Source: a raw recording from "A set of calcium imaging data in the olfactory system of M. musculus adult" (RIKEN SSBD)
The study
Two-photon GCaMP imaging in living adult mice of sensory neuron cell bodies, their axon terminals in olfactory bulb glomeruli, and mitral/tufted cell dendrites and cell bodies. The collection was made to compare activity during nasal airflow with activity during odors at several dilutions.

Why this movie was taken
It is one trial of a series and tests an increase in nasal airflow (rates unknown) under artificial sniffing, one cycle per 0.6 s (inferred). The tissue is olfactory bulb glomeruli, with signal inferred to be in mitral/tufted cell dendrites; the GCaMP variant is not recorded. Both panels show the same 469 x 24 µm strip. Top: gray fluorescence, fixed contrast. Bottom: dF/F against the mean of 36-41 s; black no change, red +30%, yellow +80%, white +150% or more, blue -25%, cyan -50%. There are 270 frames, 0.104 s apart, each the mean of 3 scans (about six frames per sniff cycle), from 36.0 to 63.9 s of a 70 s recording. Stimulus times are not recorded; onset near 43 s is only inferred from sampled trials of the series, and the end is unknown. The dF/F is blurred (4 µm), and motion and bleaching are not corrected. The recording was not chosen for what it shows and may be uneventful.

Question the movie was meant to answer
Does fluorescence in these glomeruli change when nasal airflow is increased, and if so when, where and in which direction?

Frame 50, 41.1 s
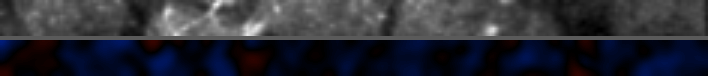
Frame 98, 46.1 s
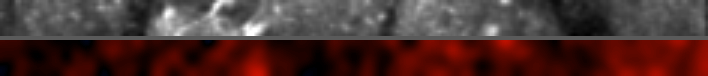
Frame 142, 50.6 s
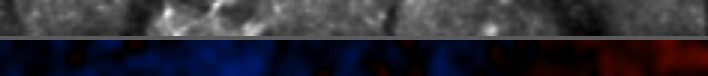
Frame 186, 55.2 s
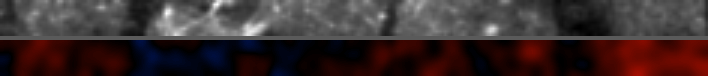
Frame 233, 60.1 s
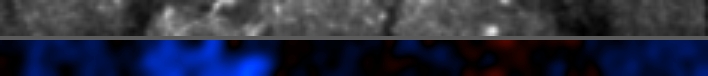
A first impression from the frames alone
Airflow step splits glomeruli into a fast onset type and a sustained sniff-following type. Seen: both territories are strongly excited at 43.9 s. The leftmost is then near rest by about 46-47 s, while the far right keeps a raised signal on many later frames (47.9, 50.3, 52.7, 55.2 s). They receive the same flow protocol, yet their decay differs several-fold. Inference: the receptor-defined sensory inputs could differ in mechanosensitive adaptation or presynaptic inhibition, so one reports the change in flow and the other its level. A short odor or pressure transient at valve switching could also drive the leftmost glomerulus; the notes report a brief 10% rise there in the odor trial too.

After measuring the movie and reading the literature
Two glomeruli adapt differently to increased nasal airflow
In one trial of stronger airflow through a mouse's nose, one smell-processing unit flared for a second or two and quieted while another stayed slightly active for about 12 seconds, but with no repeat and only two of five areas at these extremes, neither distinct types nor a cause is shown.

The test that matters most could not be run: there is no second airflow trial, no flow or pressure trace, no clean-air control and no recording of the sensory axons. What follows is one trial with five bright territories.

When airflow is inferred to rise, at about 43.6-43.9 s, all five brighten. The leftmost and far right glomeruli both reach about 85% above rest and then part. The left decays with a time constant of 1.0 s, the far right 2.0 s, with separated intervals. From 49 to 56 s the far right stays about 12% above rest, exceeding its pre-stimulus maximum in 10 of 11 sniff cycles; the left does so in 0 of 11. Motion, saturation, clipping and repeated frames do not explain this, both halves of each glomerulus agree, and the two panels give the same order. Three-scan averaging acts equally on both. Excerpting hides the longer baseline, so drift remains a limit.

Several measurements narrow the claim. The decay differs about twofold, 1.5- to 2.5-fold by baseline, not several-fold. Only one of five territories is fast and only one has a clear plateau; the other three fit neither, so two types are not shown. Both glomeruli step down after about 56 s, the left by 14.6 points; if the later level is the true zero, the left also retains 15% of its peak, against 32%. The far right was already the most sniff-modulated at rest, and its modulation rises only from 9.1 to 10.6% of local brightness (95% +0.3 to +2.8), so a 'sniff-following type' is weakly supported.

The cause is untested. In the odor trial the left glomerulus rises by 11 and 15 points near the inferred on and off switches, outside its null range. This fits sensitivity to flow change, and equally a valve or contamination transient. Against the latter as a whole account, the flow response is about 75 points and no off-bump follows it. Receptor-specific adaptation, presynaptic inhibition, bulb inhibition and cell mixture cannot be separated.

Such diversity is familiar for odors. The nearest paper opened shows adapting, sustained and facilitating glomeruli for the same odorant; others show different degrees of adaptation and a circuit contribution to it. Airflow entrains rat mitral/tufted cells. What may be new is only that two glomeruli differ during an airflow increase, and the likely source paper, which could not be opened, may already plot it. I hold it as an ordinary example of a known kind.

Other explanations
1. Valve-switch pressure change, brief flow change or odor contamination contributes to L's transient (about 25%). For: in the odor trial L rises at both on and off switches, both outside the null range, and the first precedes the odor-responding territory C3. The same events would also fit L simply being sensitive to flow change. Against: 11-15 points there, 75 in the flow trial; L shows no off-bump in the flow trial (-6.1, within the null range of -6.5 to 4.8).
2. Receptor-defined mechanosensory classes, 'change' against 'level' (about 8%). Nothing isolates the sensory input. Against: 3 of 5 territories fit neither class; L also steps down after 56 s.
3. Baseline drift or bleaching as the whole account (less than 5%): C1 falls to about -25% in both trials, so drift is real, but the half-decay order survives all baselines.
4. Motion, saturation, clipping or display (less than 3%): block-mean shifts 0.12 px or less, 0.3% saturated pixels in L at peak, none in FR, none clipped at zero, no duplicates.
5. Indicator nonlinearity or different mitral/tufted mixture: untested, possible contributor.

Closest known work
Nearest opened: PMC8059884 (passages): mouse mitral/tufted glomeruli show sustained inhalation-linked, transient, adapting and facilitating signals that differ between glomeruli for one odorant, with or without sniff coupling. Same: temporal diversity across glomeruli. Differs: odor, not airflow. Left as new: only that two glomeruli also differ during one airflow increase.
PMC8474650 (passages): glomerular outputs adapt to different degrees, more diverse than their inputs; odor only.
PMC8578712 (passages): blocking ionotropic glutamate receptors reduces adaptation in many glomerulus-odor pairs, so circuit inhibition can contribute; odor only.
PMC3027679 (passages): rat mitral/tufted cells take on a respiration-related pattern when airflow is applied; no adaptation comparison in the passages read.
PMC6597857 (passages): 22 of 231 superficial tufted and 0 of 89 mitral cells respond to clean-air inhalation.
PMC8691435 (passages): honey bee glomeruli respond to clean air, tonic there and fast-decaying in another group's hands.
Iwata et al. 2017: likely source, not opened.

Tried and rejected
Rejected as whole accounts: motion, saturation, zero clipping, duplicates, one hot spot, drift. Averaging: each frame averages 3 scans (about six frames per cycle), which can reduce sniff amplitude but applies to both territories and cannot make a 1 s against 2 s decay; sub-frame latency is not interpretable, so the one-frame onset difference is not used. Excerpting from 36 s leaves the earlier baseline and any later recovery unseen, and the undershoot depends on this. The narrow strip cuts FR. The unsubtracted detector offset scales dF/F size but not decay within a region.
Dropped: 'two types' (1 and 1 of 5), 'several-fold', and strong sniff-following by FR (+1.5 points, interval +0.3 to +2.8). No change of sniff rate found (1.64-1.71 Hz in L and FR). Searches for airflow adaptation by glomerulus gave nothing direct.

